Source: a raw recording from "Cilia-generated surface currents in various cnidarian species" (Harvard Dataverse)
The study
The authors filmed live cnidarians of many groups (corals, anemones, corallimorpharians, zoanthids, octocorals, hydrozoans, jellyfish and others), usually three specimens or colonies per species, after applying fluorescent beads to trace any water movement along the surface. No treatments or controls are recorded.

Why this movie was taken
It is one recording of that survey, Fungia sp. specimen #3, a solitary stony coral: one polyp with radial ridges and a slit mouth. A concentrated suspension of 63-75 µm beads was applied at an unrecorded time. Magnified colour video under red fluorescence lighting; beads are bright dots, clumps or clouds, and discs when out of focus. No tissue stain is recorded and cilia are not labelled. Orientation is unknown; the black border is the edge of the optics. Beads can also move by sinking, leftover flow from application or the animal's own movements, and can stick in mucus; whole-view shifts and focus or brightness changes can come from the camera or operator. About 20 µm/pixel (inferred). 300 frames, 0.1668 s apart, covering 53.0-102.9 s of a 121 s video; one frame in 5 kept, margins cropped, contrast unchanged.

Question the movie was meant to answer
Do beads move along the surface of this coral, and if so where, in which direction and how fast?

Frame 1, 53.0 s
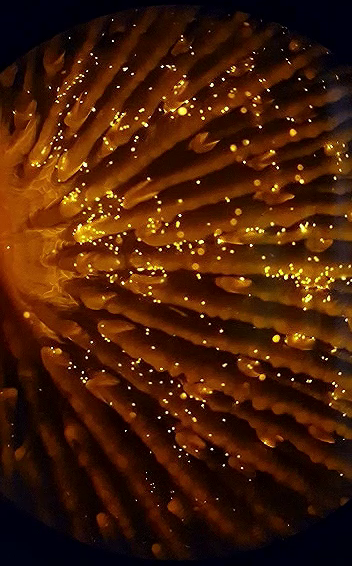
This Fungia is a single large polyp whose living tissue drapes over radial skeletal ridges, the septa, which converge on a central mouth region lined here by pale, pleated tissue. Short tentacles, many apparently contracted, sit along the septa as small lobes and pointed flaps. In other stony corals, the ectoderm carries motile cilia and secretes mucus; beating cilia drive water along the surface, renewing gases, clearing sediment and moving food. In mushroom corals, ciliary and mucus transport, tissue inflation and tentacle movement can all shift particles. The beads probe whether this surface drives such a flow, and whether it runs toward the mouth, toward the rim or along particular septa.

At 53 s the tissue looks only modestly inflated, since the septal ridges stand out sharply with deep, dark valleys between them. Beads lie scattered over ridges and valleys, with dense clusters at the inner septal ends near the mouth, around some tentacles and farther out along one sector. Mucus or tentacles may be holding those clusters, but uneven application could produce the same pattern. Soft-edged discs are beads out of the focal plane, perhaps suspended above the tissue. One frame cannot show transport; coherent bead paths against stationary septa would be needed, and sinking or leftover flow must still be excluded.

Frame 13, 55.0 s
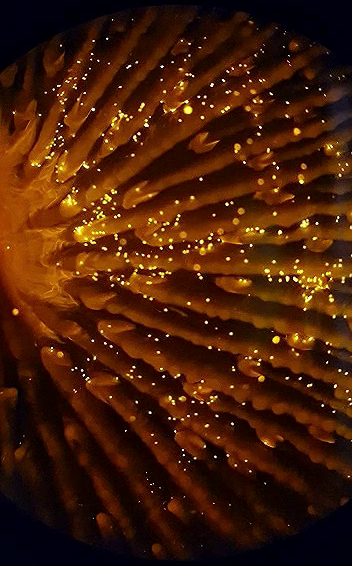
The coral is moving water over its surface mainly away from the mouth, but part of that flow already turns back. Over the dark valleys the most mobile beads slide 0.3-0.5 mm toward the rim in 2 s; typical moving beads travel at about 0.09 mm/s and the fastest twentieth at 0.2 mm/s. The septa and tentacles hold still, so this is not a camera shift. On one inner tentacle two beads do the opposite: they leave its two pointed tips and slide 0.15-0.3 mm mouthward along its flanks, while the tentacle keeps its shape. Outward ciliary beating with a local return flow along the tentacle would explain both, though the cilia are not visible.

Defocused beads, probably higher in the water, drift outward at only 0.02-0.05 mm/s. One of them, beside the mouth, heads toward the oral tissue at about 0.12 mm/s, so the overlying water does not move in one direction either. The dense clusters at the inner septal ends and the outer sector largely persist, probably held by mucus, tissue contact or slow recirculation.

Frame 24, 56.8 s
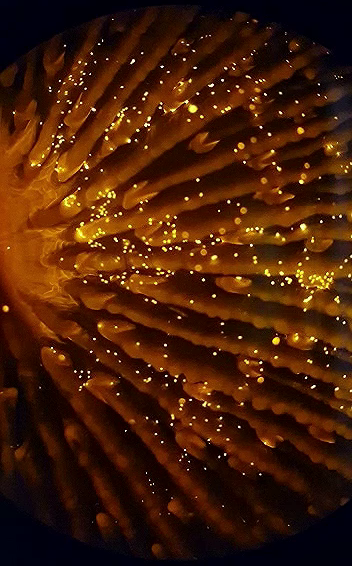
The coral's outward transport continues, and it varies strongly over short distances. The fastest bead in the outer mid-disc slides about 0.5 mm toward the rim in 1.8 s, one tracked bead in ten moves more than 0.24 mm, and many barely advance, although septa and tentacles stay put. Two touching beads come off the edge of a tentacle and cross a valley onto the next septum, moving 0.23 mm (0.13 mm/s), so the path is not simply along the valleys. Near the rim other beads are turning through a small circuit about 0.2 mm across, and one beside the inner tentacle runs mouthward at 0.15 mm/s. Opposed streams lying this close together point to locally directed ciliary driving rather than a single bath current.

Defocused beads creep at about 0.01-0.06 mm/s. If they lie higher in the water, as seems likely, flow is strongest near the tissue. The defocused bead beside the mouth keeps its contrary course at about 0.1 mm/s, whereas a sharp bead on the oral tissue does not move. The inner clusters and outer clump persist.

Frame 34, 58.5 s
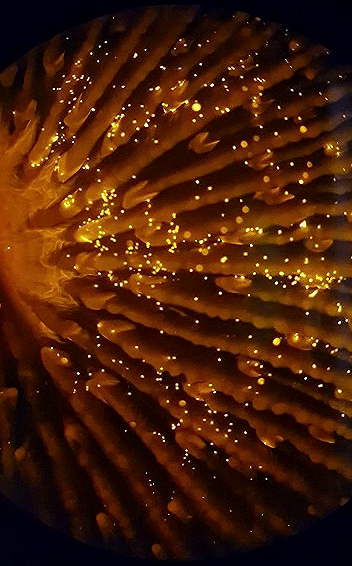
The coral's surface flow fans out toward the rim on both sides of the disc, but between the inner septa it is looping. In a pocket beside two inner tentacles beads are travelling round a circuit about 0.3 mm across that takes roughly 6 s, and a similar loop turns next to a neighbouring inner tentacle. Cilia driving water outward along the valley and back over the adjoining crest or tentacle could make such eddies; in other corals ciliary beating is known to produce vortices close to the tissue [PMC7200650].

Elsewhere transport stays outward: the fastest sharp beads cover about 0.37 mm in 1.7 s (0.22 mm/s), and the touching pair moves 0.19 mm along its septum (0.12 mm/s). Septa and tentacles hold still.

Defocused beads move at 0.01-0.05 mm/s, and over one side of the disc their headings begin to cut across the septa, as expected of beads suspended above the relief. The contrary bead beside the mouth keeps about 0.1 mm/s and reaches the edge of view. Beads in the clusters rearrange while the clusters remain, consistent with partial trapping in such loops.

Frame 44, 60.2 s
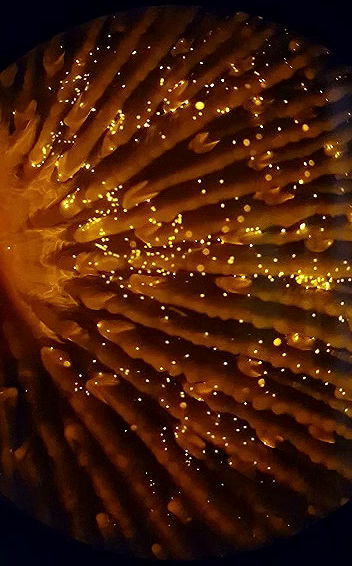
The coral's surface transport reaches over a septal crest as well as the valleys. In the mid-disc the pair of touching beads travels outward along a ridge, covering 0.15 mm in 1.7 s (about 0.09 mm/s), while the fastest mid-disc beads over neighbouring valleys advance 0.26-0.3 mm. Cilia on both crest and valley ectoderm could drive this, although a shared water layer carrying beads over the relief would look similar.

The defocused beads close to that pair are not stuck: they creep at 0.01-0.03 mm/s, and several cut obliquely across the septa without following them. That course fits beads suspended in slow water above the ridges rather than beads attached to raised tissue.

The bead groups among the inner tentacles keep turning over. Some members run mouthward at 0.13 mm/s while their neighbours move outward, so the apparent loosening is at least partly circulation in local eddies, not only release from mucus. The outer clump stays in place above a tentacle whose rim carries a fixed row of beads, and one bead on the oral tissue remains still.

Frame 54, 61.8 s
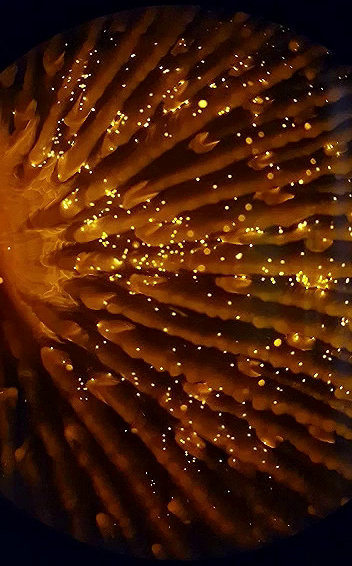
The coral's surface flow crosses the septa as well as running along them. Beside an inner septum a short rod of joined beads slides obliquely outward across a valley onto the next ridge, covering 0.4-0.5 mm in 1.7 s (about 0.27 mm/s). It keeps its shape throughout, so its beads are bound together, by mucus or simply by adhesion; no mucus is visible. By the end of the interval it begins to turn as it reaches the crest, which suggests that its two ends lie in streams of different speed or direction.

Other beads are part-way round small circuits: one beside an inner tentacle is about 0.2 mm across and takes 6 s, and another between septa farther out is 0.4 mm across. The flow therefore recirculates between the relief while passing material outward.

The touching pair continues rimward by 0.18 mm (0.11 mm/s), the outer clump persists, and the sharp bead on the oral tissue stays put. A defocused bead appears at the edge of view over the oral tissue near 61.2 s; its route is unknown.

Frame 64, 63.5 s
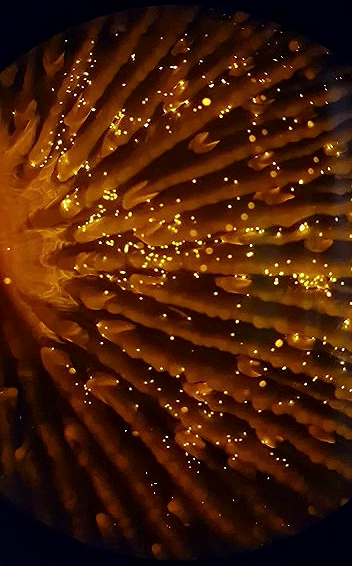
The coral's small-scale eddies now show clearly. The rod of joined beads swings through about a right angle in roughly a second after reaching the septal crest, as a body caught between unlike streams would. Beads of the inner group are circling too, on circuits 0.15-0.25 mm across lasting 3.5-7 s, and so are beads in the pocket between two inner tentacles (0.4 mm, 8.5 s) and in the outer clump above its tentacle (0.3 mm, 7.5 s). All turn in the same sense at a given site, so these clumps are partly populations of trapped, circulating beads rather than stationary deposits. Ciliated ridges and tentacles driving opposed streams could sustain this.

Net transport stays outward: mid-disc beads advance up to 0.3 mm in 1.7 s, and the touching pair 0.22 mm (0.13 mm/s).

Over the oral tissue the newly arrived defocused bead moves 0.14 mm away from the edge of view, toward the pleated inner septa (0.08 mm/s), while a sharp neighbour stays still. It probably rides in water above the tissue, so it reports the overlying layer rather than surface transport, and it is not being drawn to the mouth.

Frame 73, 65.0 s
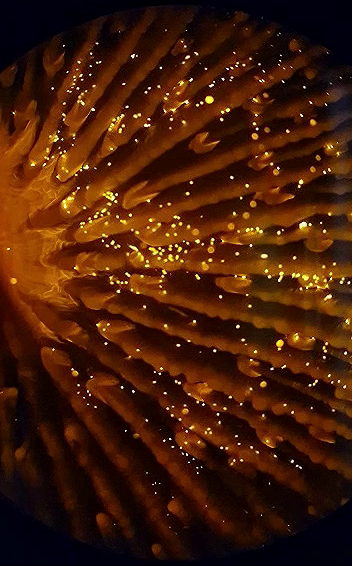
The coral keeps carrying beads rimward with no sign of weakening; typical moving beads still travel at 0.09 mm/s. The touching pair on the septal crest moves 0.29 mm in 1.5 s, raising its speed from 0.13 to 0.19 mm/s, and a loose stream of beads near the rim in another sector covers 0.4-0.45 mm (about 0.3 mm/s). Steady overall speed favours ciliary driving over decaying leftover flow, while the pair probably just entered a faster stream.

Return flow is as sharp as the outward flow in places. Beside the base of an inner tentacle one bead runs 0.29 mm mouthward at 0.25 mm/s, and beads around neighbouring tentacles follow circuits up to 0.5 mm across in 7-11 s. Particles can therefore be delayed near tentacles without being stuck.

Over the oral tissue the defocused bead continues toward the septa at 0.08 mm/s on a nearly straight course, unaffected by the pleats below. The outer clump keeps circulating in place above its tentacle.

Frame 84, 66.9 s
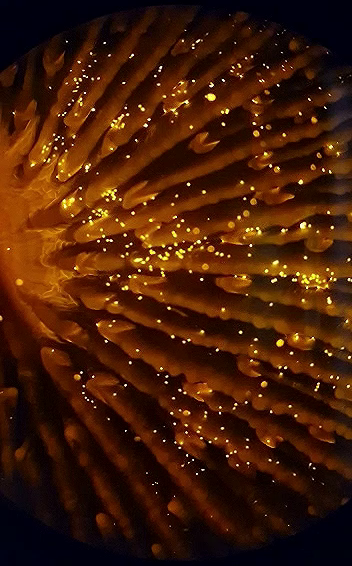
The coral's outward transport remains steady, while the bead group beside an inner septum turns over rather than simply stretching. Some of its beads advance along the septum as others run mouthward 0.22 mm at 0.19 mm/s, so the patch elongates and folds within a local eddy. In the pocket between two inner tentacles beads complete circuits about 0.3 mm across in roughly 6 s. Near the rim the fastest stream carries beads 0.45-0.55 mm in 1.8 s (0.25-0.3 mm/s).

The touching pair covers 0.27 mm (0.15 mm/s), angling across its septum, so its acceleration has not continued.

Defocused beads keep creeping at 0.02-0.04 mm/s, and in the mid-disc their headings swing together until several cross the septa almost at right angles. They are therefore not attached to tissue. A shared change of heading unrelated to the ridges suggests a weak, variable drift in the water above the coral, overlying the near-tissue flow.

The outer clump becomes more compact as circulating and arriving beads close up. Over the oral tissue the defocused bead still heads toward the septa, at about 0.07 mm/s.

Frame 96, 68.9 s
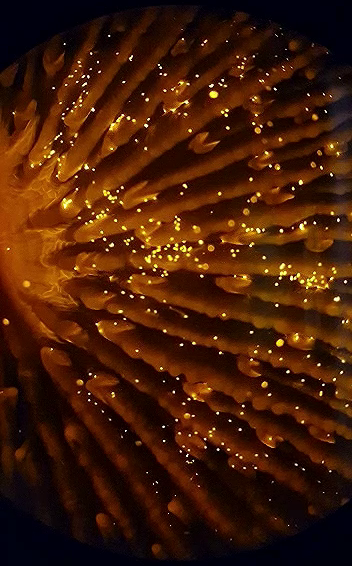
The water over the coral's oral tissue now shows a shared current rather than one wandering bead. The defocused bead advances another 0.15 mm toward the septa (0.075 mm/s), and a second defocused bead that has entered behind it takes a similar course at 0.06 mm/s. A sharp bead nearby stays fixed, so the tissue itself is not carrying them. Because both are out of focus and cross the folds smoothly, they probably ride above the surface; ciliary pumping from the tissue below or a broader circulation of the bath could drive them.

Close to the tissue, beads keep circling. In the pocket between two inner tentacles they complete circuits about 0.3 mm across in 6-7 s, and slower circuits persist in the outer clump. Over the same 2 s, near-rim beads run out 0.5 mm (0.26 mm/s), so recirculation and export go on together. The group beside the inner septum becomes more compact as it turns over, without its trailing beads being firmly held. Beads perched on a tentacle farther out stay put, probably stuck to tissue or mucus.

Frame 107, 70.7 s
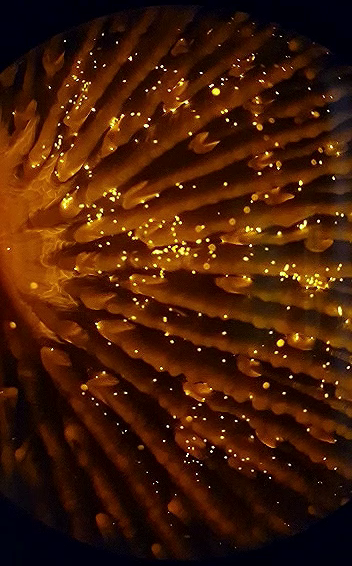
The coral's outward flow continues. Over the oral tissue the two defocused beads each advance about 0.15 mm in 1.8 s (0.08-0.09 mm/s), while a sharp neighbour stays fixed. Beyond the mouth on the same side other defocused beads creep outward at 0.07 mm/s near the inner septa and 0.05 mm/s farther out. A stream spreading over a widening disc would slow this way, but differing heights could also explain it. Discs in the mid-disc drift at only 0.02-0.04 mm/s and cross the septa, so this upper layer does not follow the ridges.

Near the rim two touching beads, or one elongated clump, move 0.22 mm across a septum (0.12 mm/s) and rotate through roughly a right angle. Such turning fits a flow gradient between neighbouring patches, as do the circuits, about 0.2-0.5 mm across in 5-8 s, that beads follow among the inner tentacles.

The inner group packs into a row along its septum while some beads around it run mouthward. The outer clump persists.

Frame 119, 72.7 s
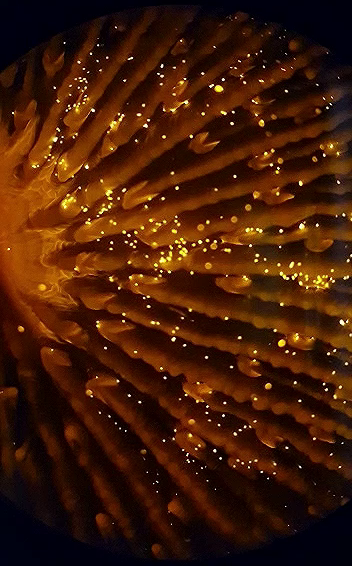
The coral keeps beads turning near its inner tentacles while the fastest stream empties toward the rim. The inner group swings from lying along its septum to lying obliquely across it, with its mouthward end crowding and sweeping round. Circuits tracked beside it, 0.3 mm across in about 6.5 s and always in the same sense, indicate that the whole group is rotating in an eddy, with no need for an obstacle. Beads near another inner tentacle circle in 4-7 s, and in a nearby valley a tight handful scatters. Close to the rim several beads cover about 0.6 mm in 2 s (0.3 mm/s).

Both defocused beads over the oral tissue advance 0.17-0.18 mm (near 0.09 mm/s), the leader reaching the pleated tissue, while their sharp neighbour does not move. On the same side a disc near the inner septa creeps outward at 0.075 mm/s and those farther out at 0.04-0.05 mm/s, whereas mid-disc discs drift at 0.01-0.04 mm/s. None of this upper layer is quite still. The outer clump persists.

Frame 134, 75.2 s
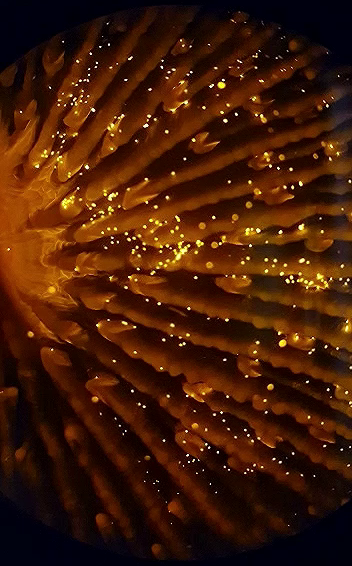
The water over the coral's oral tissue carries beads across the pleated margin without stalling. The leading defocused bead moves 0.19 mm in 2.5 s (0.08 mm/s) over the pleats, and the second covers 0.22 mm behind it, while their sharp neighbour stays fixed. A straight, even course over such folded tissue suggests that both ride above the folds. In that sector other discs drift at 0.07 mm/s near the inner septa and 0.04-0.06 mm/s farther out, slower over the rest of the disc.

At the surface the inner group draws out into an oblique row across its septum, consistent with rotation and shear in the eddy there. In the pocket between two inner tentacles beads keep circling, with circuits 0.25-0.45 mm across lasting about 7 s. Along the mid-disc valleys beads advance 0.35-0.45 mm (up to 0.18 mm/s), so the outward flow passes alongside these eddies.

More beads approach the outer clump from the mouth side. A row fixed to the tentacle rim beneath it stays put, while loose beads above shift about.

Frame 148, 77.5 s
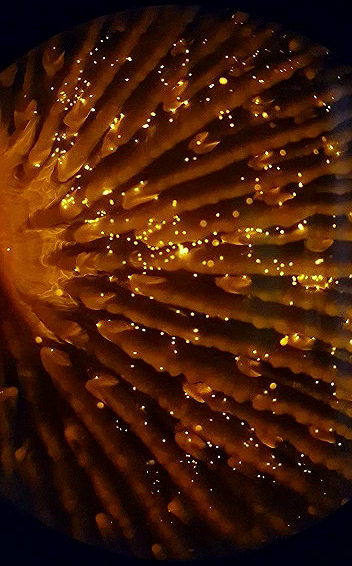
The coral's surface flow gathers beads as well as spreading them. The inner group, drawn into an oblique row at 75.2 s, draws together into a bright, compact knot within half a second, then shifts only slightly. Around it looser beads string out along both sides of the septum and circle back, so the knot probably forms where limbs of the local eddy meet beside the tentacle edge; mucus binding the beads is possible but unseen. Beads around the neighbouring contracted tentacle also follow a circuit about 0.3 mm across in 6 s.

The outer clump tightens as loose beads close up above the tentacle that carries it. The touching pair, now well out along its septum, moves 0.34 mm (0.15 mm/s), and the faster near-rim beads keep 0.25-0.3 mm/s, so export is undiminished.

The two defocused oral beads keep their outward course at 0.07-0.08 mm/s, the leader crossing the pleated margin, and their sharp neighbour stays put. Other discs range from about 0.07 mm/s near the inner septa to 0.01 mm/s.

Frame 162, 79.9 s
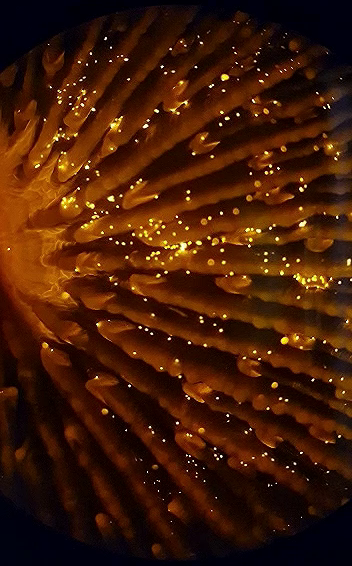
The coral partly releases and partly keeps its gathered beads while the outward flow runs on. The knot beside the inner septum stays within about 0.1 mm of its place, but its bright core thins. Beads mouthward of it leave as a loose column, turn and come back toward it, on circuits about 0.3 mm across in 4-5 s. It is therefore a slow spot fed by recirculation, perhaps with some mucus, rather than a firmly bound pellet.

The outer clump bends from a nearly straight row into a shallow crescent without travelling rimward. Below it a fixed row marks the tentacle rim, and the loose beads rearrange above it, which fits circulation over the tentacle. Just beside it the touching beads slide 0.64 mm rimward in 2.3 s (0.27 mm/s), so the trap is local.

Mid-disc beads elsewhere advance up to 0.36 mm (0.15 mm/s). The defocused oral beads continue outward at 0.06-0.07 mm/s, and one over the inner septa matches them, supporting a shared stream. Discs in the mid-disc keep drifting across the septa at 0.02-0.04 mm/s.

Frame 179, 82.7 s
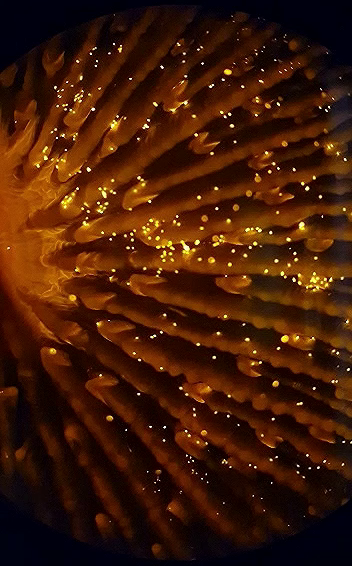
The coral opens up its gathered beads while others circle near the mouth. The knot's bright core narrows almost in place and beads mouthward of it spread obliquely across the septal crest, so it behaves as a leaky slow spot. Nearer the mouth a loose group drifts from an inner tentacle into the next valley; circuits 0.4-0.6 mm across nearby suggest that it is turning rather than simply leaving.

Two beads starting only about 0.13 mm apart show how fine the flow structure is: one travels 0.55 mm rimward in 2.8 s (0.19 mm/s), the other about 0.24 mm (0.09 mm/s). Differing height in a sheared ciliary layer, or mucus drag on the slower one, could explain this; uniform bath drift could not alone.

The outer clump's crescent fills into a compact mass, with beads still circling above the tentacle. The defocused oral beads keep their course at 0.06-0.07 mm/s. The second of them passes directly over a bead stuck to an inner tentacle without disturbing it, so the two lie at different heights.

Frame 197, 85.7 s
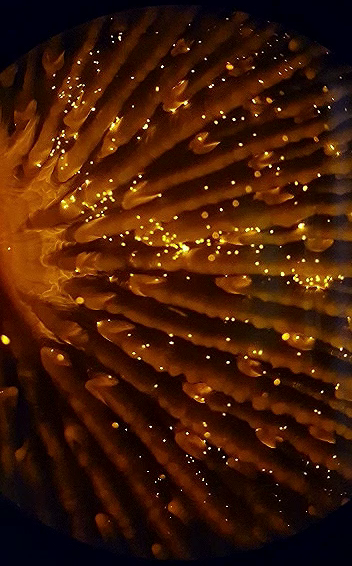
The stream above the coral's oral tissue is being resupplied from beyond the view. A large bright bead or clump enters beside the mouth about 1 s into the interval and heads outward behind the beads ahead of it, soon at about 0.09 mm/s. Those beads cover 0.15-0.19 mm in 3 s, as does a disc over the inner septa, while the sharp oral bead stays put. Repeated arrivals on similar courses argue against a small eddy there, but because these beads ride above the tissue, sustained ciliary pumping and a steady bath circulation remain equally possible.

Near the inner tentacles beads keep circulating, on circuits 0.2-0.5 mm across in 4-9 s, and one group draws into an oblique row across its septum as it turns. The knot keeps its place while beads mouthward of it string out toward it and another runs back toward the mouth at 0.19 mm/s. The outer clump loosens from a compact mass into a row above its tentacle. Both exchange beads within weak slow-flow or mucus-held spots rather than binding them permanently.

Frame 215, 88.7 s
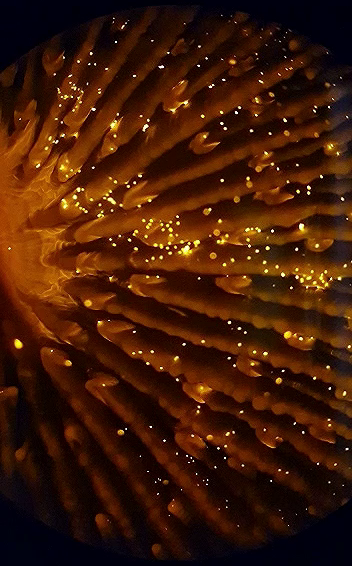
The coral's tentacles organise the flow around them. Mouthward of the knot the crowded beads open within about 1.5 s into a ring around a rounded, contracted tentacle, while others line up beside it toward the knot, which keeps its place. Circulation around the lobe, seen here as a circuit about 0.2 mm across in 4 s, would explain the ring better than sticking, because its beads keep moving.

Another inner tentacle shows the return flow directly. A bead resting at one of its pointed tips slips off and slides 0.18 mm mouthward along the flank in 2 s (0.09 mm/s), without any bending of the tentacle. Flow back along tentacles beside outward flow in the valleys would keep bringing particles past the same tissue, whether or not it samples them.

Above the surface the large bead or clump travels at 0.09 mm/s behind slower leaders (about 0.06 mm/s), and the sharp oral bead remains fixed. Beads in the outer clump continue to circle above their tentacle, in about 8 s, as the clump tightens again.

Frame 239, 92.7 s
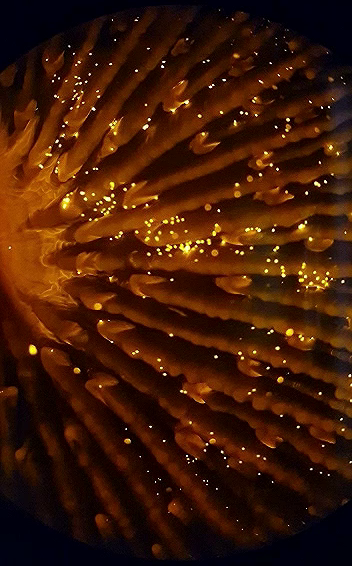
The slow stream above the coral's oral tissue spreads as it moves outward. Over 4 s the large bead or clump travels 0.32 mm (0.08 mm/s) and gains on the leader beyond the oral margin, which covers 0.23 mm (0.06 mm/s). That leader, a bead over the inner septa and one farther out all keep near 0.05-0.06 mm/s, on headings that diverge roughly as the septa do. In the mid-disc, however, defocused beads cross the septa steeply at 0.02-0.04 mm/s, so ridge-directed cilia do not steer this layer everywhere. Diverging overlying water, whether drawn along by the ciliated surface or left by bath circulation, fits better. The sharp oral bead stays put.

At the surface the ring around the lobe thins as its beads redistribute along one flank toward the still-stationary knot. Nearer the mouth scattered beads gather between two tentacles while others circle there in 3-14 s, so retention is weak and largely recirculating. Beads cross obliquely toward the outer clump, which loosens without leaving.

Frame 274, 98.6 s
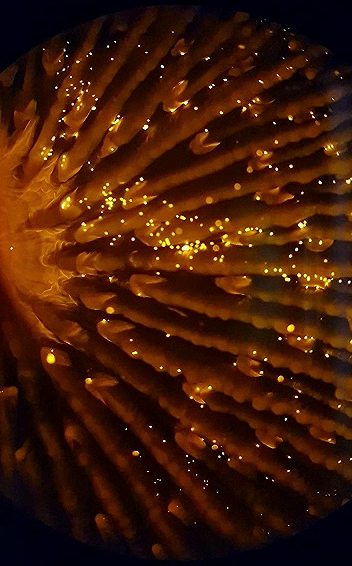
The slow stream carries its beads over the coral's innermost tentacles without stalling them. The large bead or clump moves steadily for 0.40 mm in 5.8 s (0.07 mm/s) and now overlies a tentacle, while its leader covers 0.31 mm (0.05 mm/s) and reaches the edge of another. Neither tentacle bends or grasps, so the beads probably pass above them and trigger no visible feeding response. Both beads moved near 0.09 mm/s by the oral tissue and slowed outward, as a spreading stream would, but the large one now travels slower than its leader did over the same stretch, so the stream is weakening as well.

The surface flow shows no such decline. Sharp beads keep their typical 0.08 mm/s, near-rim beads cover up to 1.6 mm in 5.8 s (0.28 mm/s), and circuits near the inner tentacles still take 4-8 s. Beside an inner tentacle base a bead runs mouthward 0.29 mm at 0.25 mm/s.

The outer clump flattens into a row with a file of beads trailing behind it. The knot keeps its core, with beads spreading rimward. The sharp oral bead, fixed until now, starts to creep very slowly.

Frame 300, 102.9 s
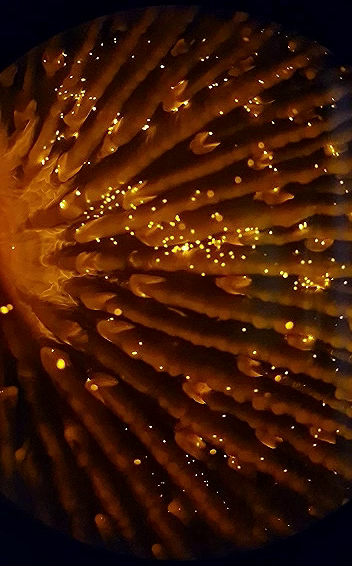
The coral's near-tissue flow keeps its strength while the stream above the oral tissue fades. Two touching defocused beads enter beside the mouth about 2 s into the interval and head outward, so supply continues. But the large bead or clump covers only 0.23 mm in 4.3 s (0.05 mm/s) over its tentacle, its leader 0.17 mm (0.04 mm/s), and discs over the inner septa and farther out also fall to about 0.04 mm/s. They slow together in different places. Discs in the mid-disc still drift at 0.03-0.04 mm/s, and sharp beads keep their outward average near 0.05 mm/s, so the change belongs to the overlying water on this side rather than to the surface drive; its cause is unknown.

The inner group, compact at first, unfolds into an oblique band across its septum as it turns, with a circuit of 0.25 mm in 6 s beside it and some beads running mouthward at 0.16-0.18 mm/s. Beads spread over the crest rimward of the knot while its core stays put. The outer clump shortens above its tentacle as the trailing file thins. No tentacle grasping accompanies these changes, so feeding capture remains unsupported.

